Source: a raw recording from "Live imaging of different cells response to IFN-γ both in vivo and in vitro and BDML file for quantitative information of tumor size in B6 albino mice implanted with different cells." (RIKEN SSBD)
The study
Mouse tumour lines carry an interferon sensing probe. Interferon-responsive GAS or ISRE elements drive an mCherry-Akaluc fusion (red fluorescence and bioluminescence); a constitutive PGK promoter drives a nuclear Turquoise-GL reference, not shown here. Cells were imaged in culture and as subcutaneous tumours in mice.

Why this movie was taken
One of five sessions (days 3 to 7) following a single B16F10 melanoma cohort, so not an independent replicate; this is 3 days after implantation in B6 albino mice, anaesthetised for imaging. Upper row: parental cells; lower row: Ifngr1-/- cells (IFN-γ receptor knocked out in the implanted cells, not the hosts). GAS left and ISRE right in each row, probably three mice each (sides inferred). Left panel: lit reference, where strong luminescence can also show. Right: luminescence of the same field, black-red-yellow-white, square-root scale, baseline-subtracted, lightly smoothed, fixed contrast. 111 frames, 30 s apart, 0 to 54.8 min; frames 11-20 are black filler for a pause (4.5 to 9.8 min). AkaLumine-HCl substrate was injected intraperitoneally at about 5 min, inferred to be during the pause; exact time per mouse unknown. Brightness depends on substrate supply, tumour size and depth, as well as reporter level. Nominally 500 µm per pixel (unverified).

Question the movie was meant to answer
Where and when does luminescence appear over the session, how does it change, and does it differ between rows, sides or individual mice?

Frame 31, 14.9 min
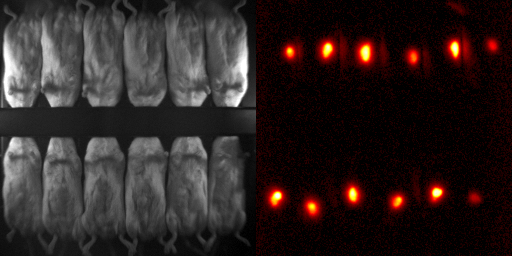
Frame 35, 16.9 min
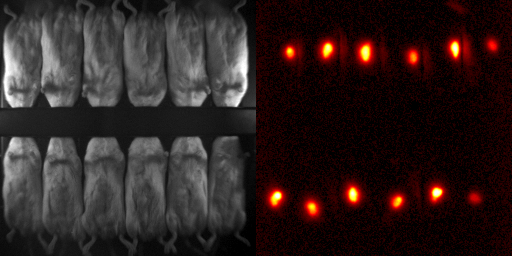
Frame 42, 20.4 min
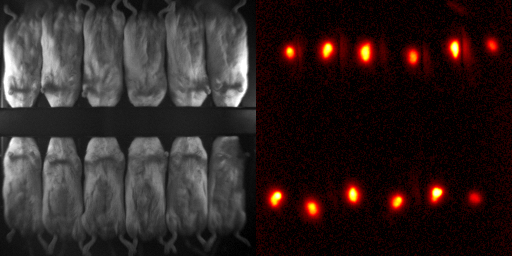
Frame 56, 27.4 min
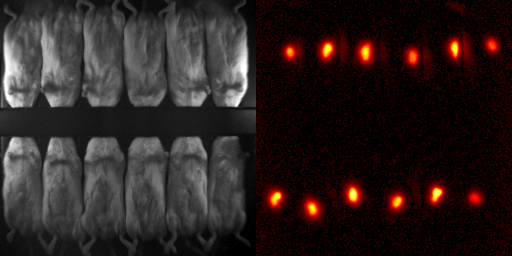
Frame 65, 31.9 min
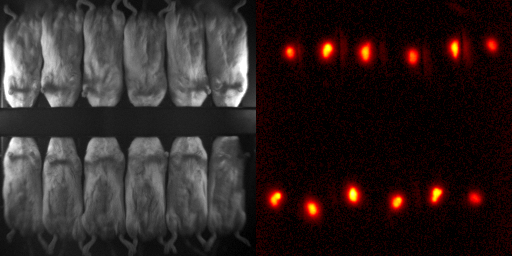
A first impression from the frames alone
Two lobes of one implant exchange dominance while the mouse lies still. Frames: each tumour starts with a bright head-side lobe and a dimmer tail-side lobe. The tail-side lobe equals or overtakes it by about 37 min (GAS) and 45 min (ISRE). Both lobes share one mouse, one blood supply of AkaLumine and one injection time, so a uniform fall in substrate should dim them in proportion. Inference: the lobes fill and empty separately through local perfusion or diffusion, or the brighter lobe depletes substrate or wears out its Akaluc sooner. Whole-tumour curves would then mix several kinetic pools, and the brighter lobe at one moment need not hold more interferon-driven enzyme.

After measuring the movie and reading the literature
Two ends of one tumour light up out of step
After one dose of light-producing substrate, the head-side part of 3 of 12 mouse tumours brightened and faded faster than the tail-side part a few millimetres away, so which end looks brightest can depend on when the picture is taken; the cause was not tested.

What cannot be tested comes first: there is no second dose, perfusion marker or section, so the cause is inferred.

Seen: on day 3, 3 of 12 tumours (first, second and fifth lower-row mice) shift light from the head-side to the tail-side half by 2.65- to 4.60-fold; none of the 6 upper-row tumours reaches 1.5-fold. In the two named tumours the lobes lie 6-7 pixels apart (nominally 3 mm). Their head lobes peak at 15.0 and 17.5 min and end near a fifth of peak; their tail lobes peak at 20.0 and 26.4 min and keep 41% and 72%. "Exchange dominance" fits the fifth mouse (0.05 to 1.24, crossing near 44 min). The first only reaches parity, at about 43-47 rather than 37 min. By fitted total light the order differs: the first crosses at 23 min and the fifth never does.

Processing is an unlikely source. A synthetic fixed-pattern tumour passed through noise, clipping and display rounding does not show the shift, movement after the pause is at most 0.1 pixel, and clipping ends by frame 41. The raw camera files were not available.

In these three mice the shift is present in 10 of 15 sessions and in none on day 7. They are presumably the same animals, so this is persistence, not replication. Weakening is not steady: the second mouse is strong on day 6. Brightest-spot moves also occur in the upper row (3 of 30 sessions against 5 of 30), so nothing here is a genotype effect.

Unequal filling and emptying of substrate within a graft is the best explanation (about 60%): the tail lobe peaks minutes later. Against it, in the first and fifth mice only about a fifth of the half-tumour change precedes the head peak; most is a difference in fade. Faster substrate use in the brighter lobe is therefore a serious rival (about 30%), helped by the tendency of brighter tumours to fade more, and hindered on day 3 by the third mouse, about as bright but fading far less. Two fits do not separate them.

The probable source paper (PMC10511040) used a flank injection in Matrigel and each mouse's maximum intensity; the passages read do not discuss regional kinetics. The nearest known result, late peaks in young whole tumours read as immature vessels, is PMC2910476. What is left as new is the difference between parts of one graft, an expected extension.

The practical warning holds for such tumours: a snapshot, or the maximum, need not rank reporter content between their parts. Nothing here bears on interferon response.

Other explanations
1. Faster local use of substrate in the brighter lobe, alone or on top of supply (about 30%). For: most of the divergence comes during the fade; brighter tumours tend to fade more within a movie (Spearman -0.81, -0.36, -0.69, -0.73, -0.41, days 3-7; days 4 and 7 not significant), and K3 on day 5, the brightest tumour and clipped, ends at 0.063 of peak. Against: on day 3 the K3 core is about as bright (0.91 against 0.99 and 0.95, the K1 value limited by clipping) but ends at 0.45 of peak against 0.18-0.19; K2 shifts while dim (peak 0.53); in K5 the ratio still rises after the tail lobe is brighter.
2. Akaluc wear-out as the main cause (about 4%). Under equal substrate, turnover-linked loss should hit both lobes in proportion (inference); not tested, no second dose.
3. Enzyme saturation in the better-supplied lobe: may add; AkaLuc cells plateau near 20 uM AkaLumine in vitro (PMC8803776).
4. Movement, clipping, smear or display (about 3%): checks.
5. Local hypoxia or new transcription within the hour (about 3%): not tested; hypoxia is reported to dim luciferase light (PMC3723249).

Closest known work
Nearest: PMC2910476 (passages read): whole subcutaneous tumours after s.c. D-luciferin peak later soon after implantation; the authors attribute this to immature vessels. Same: timing that changes over days, read as delivery. Differs: one ROI per tumour, D-luciferin. Left as new: the difference between two parts of one graft, and the 5-9 min lag between them, with AkaLumine.
PMC3460997 (passages read): dynamic BLI compared with power Doppler after vascular disruption; whole-tumour curves.
PMC9454770, PMC3427339, PMC4695192 (passages read): vascular disruption; no lobe-by-lobe luciferin curves in the passages read.
PMC8803776 (passages read): i.p. AkaLumine gives an early peak and rapid fall; not within tumours.
PMC3723249 (passages read): hypoxia and hypoperfusion lower the light; no regional time course in the passages read.
PMC11360231 (title and abstract opening only): perfusion anisotropy in mouse flank tumours, by staining.

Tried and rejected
Lag against depletion fits: not decisive. General tailward delay: rejected as a claim; tail half peaks 2 min or more later in 11 of 30 lower-row and 5 of 30 upper-row tumour-sessions, and the head half later in 1 and 2 (K4 on day 7 by 9.5 min). Lobe swap as a lower-row trait: brightest pixel moves 4 px or more in 5 of 30 lower-row and 3 of 30 upper-row tumour-sessions (P3 and P6 day 6, P4 day 7). Tail is also away from the image centre and mice are resampled, so no genotype claim. Early brightness against pixel timing: bright pixels usually emit earlier, but halo mixing limits its use. Late-lobe positions in a check were chosen by their gain, so a rise is partly built in; the half-tumour test is not. The smear test used one smoothing level already in the data; the raw camera files were not available. Ten literature searches found no lobe-resolved luciferin kinetics; weak evidence of absence.

